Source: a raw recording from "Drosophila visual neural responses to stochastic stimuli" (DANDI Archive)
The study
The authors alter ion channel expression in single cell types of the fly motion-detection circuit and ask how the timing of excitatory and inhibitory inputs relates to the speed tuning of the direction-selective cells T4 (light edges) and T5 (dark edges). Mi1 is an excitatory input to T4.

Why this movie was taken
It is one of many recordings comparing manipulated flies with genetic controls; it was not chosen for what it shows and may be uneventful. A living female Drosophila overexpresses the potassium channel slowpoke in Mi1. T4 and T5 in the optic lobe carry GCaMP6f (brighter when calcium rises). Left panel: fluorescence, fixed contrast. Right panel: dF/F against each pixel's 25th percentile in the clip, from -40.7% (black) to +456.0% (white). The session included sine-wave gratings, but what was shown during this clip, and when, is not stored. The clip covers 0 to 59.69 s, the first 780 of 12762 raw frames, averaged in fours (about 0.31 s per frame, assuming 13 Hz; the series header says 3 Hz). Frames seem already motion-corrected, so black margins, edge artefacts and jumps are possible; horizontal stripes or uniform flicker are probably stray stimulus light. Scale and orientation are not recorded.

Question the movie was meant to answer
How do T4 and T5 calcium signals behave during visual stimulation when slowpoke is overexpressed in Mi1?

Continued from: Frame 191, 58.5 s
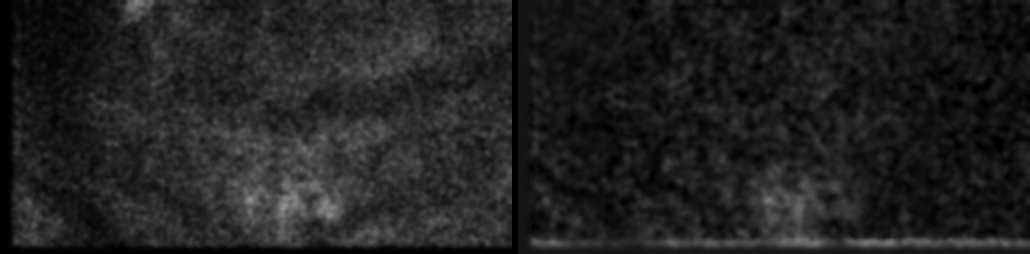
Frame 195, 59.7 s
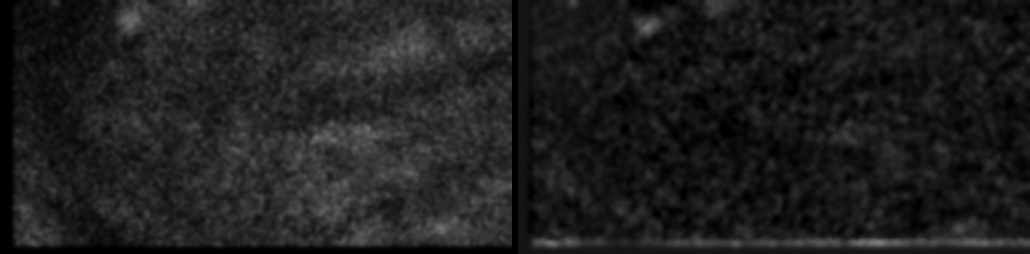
A local bout of T4/T5 activity runs its course in about a second, and calcium clearance probably explains most of its end. Within the mottled patch, a compact cluster on the far-strip side brightens strongly at 58.8 s while the rest of the patch starts to fade. By 59.1 s a narrow process appears to link it to a weakly raised band beside the cleft. Cluster and band then dim together at 59.4 s, keeping their places as the layers stay recognisable.

The last loss, by 59.7 s, is less clean because the brain shifts again: the resting bright spot at the upper border moves into the field, and its dF/F rise there is displacement, not new activity.

T4/T5 can therefore still produce brief local responses with slowpoke raised in Mi1. Vision probably drives this one, since other flies in the dataset, including a control, also show a burst peaking near 59 s. Whether slowpoke alters its timing needs stimulus times and matched measurements from controls.

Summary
T4 and T5 compare differently timed inputs from neighbouring points in the eye and report moving light or dark edges. Mi1 helps drive T4, and extra slowpoke should probably shorten Mi1's signals. In this clip the strongest events are two ordered sweeps of calcium along T4/T5 processes, probably axon terminals in the lobula plate. From about 12.0 to 13.0 s activity passes from the near end of the strip to its far part; from 34.5 to 35.7 s it passes back the other way, nearer the dark cleft. The upper band and a neighbouring neuropil join in. Landmarks barely move meanwhile, so brain movement is a minor factor. Other flies, including a genetic control, show sweeps in the same directions at nearly the same times, so moving visual edges are the likely cause. Around the sweeps, local groups take turns: a far segment from about 4 to 12 s, a joint rise at 10.5 s, bursts at 16.3, 19.1, 24.0 and 28.6 to 32.9 s, and bouts from 38.5 s to the end, with quiet gaps near 21, 26.5, 46.8 and 57.2 s.

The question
With slowpoke overexpressed in Mi1, T4/T5 still respond strongly and in retinotopic order, in both directions along the strip. Each sweep crosses the strip in about a second, each group clearing within roughly another second. That is the movie's main answer. It does not show whether slowpoke changes speed tuning. Stimulus times are not stored, though the shared timing across flies shows when much of the drive arrives. GCaMP6f labels both T4 and T5, so spared T5 could hide a change in T4. Clipping hides the peaks at 12.9 and 34.5 s, frames are 0.3 s apart, and planes differ between flies, so sweep speeds should not be compared directly. Frames from 14.5 to 15.1 s are truly displaced and unsafe.

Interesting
1. The two sweeps run in opposite directions at different depths in the strip. They may be T4/T5 subtypes with opposite preferences, which end in adjacent lobula plate layers (PMC5582866). I am fairly sure of the sweeps, less sure of the layers. Edges in four directions, with layers marked, would test it.

2. Four other flies, including a control and two with the same manipulation, also sweep at about 23–26 and 45–48 s, but this fly shows only local activity then. The plane, the part of the eye sampled or one edge contrast could explain it; slowpoke alone does not, since other manipulated flies sweep. Separate light and dark edges, with T4 and T5 labelled apart, would help.

3. Some groups stayed raised or refired for seconds, such as the central cluster (48.3–51.4 s) and the lower cluster, which peaked every 1.2 to 1.5 s from 28.6 to 32.9 s. This suggests sustained or repeated input. I am moderately sure. The stimulus log and a recording in darkness would separate visual from spontaneous drive.

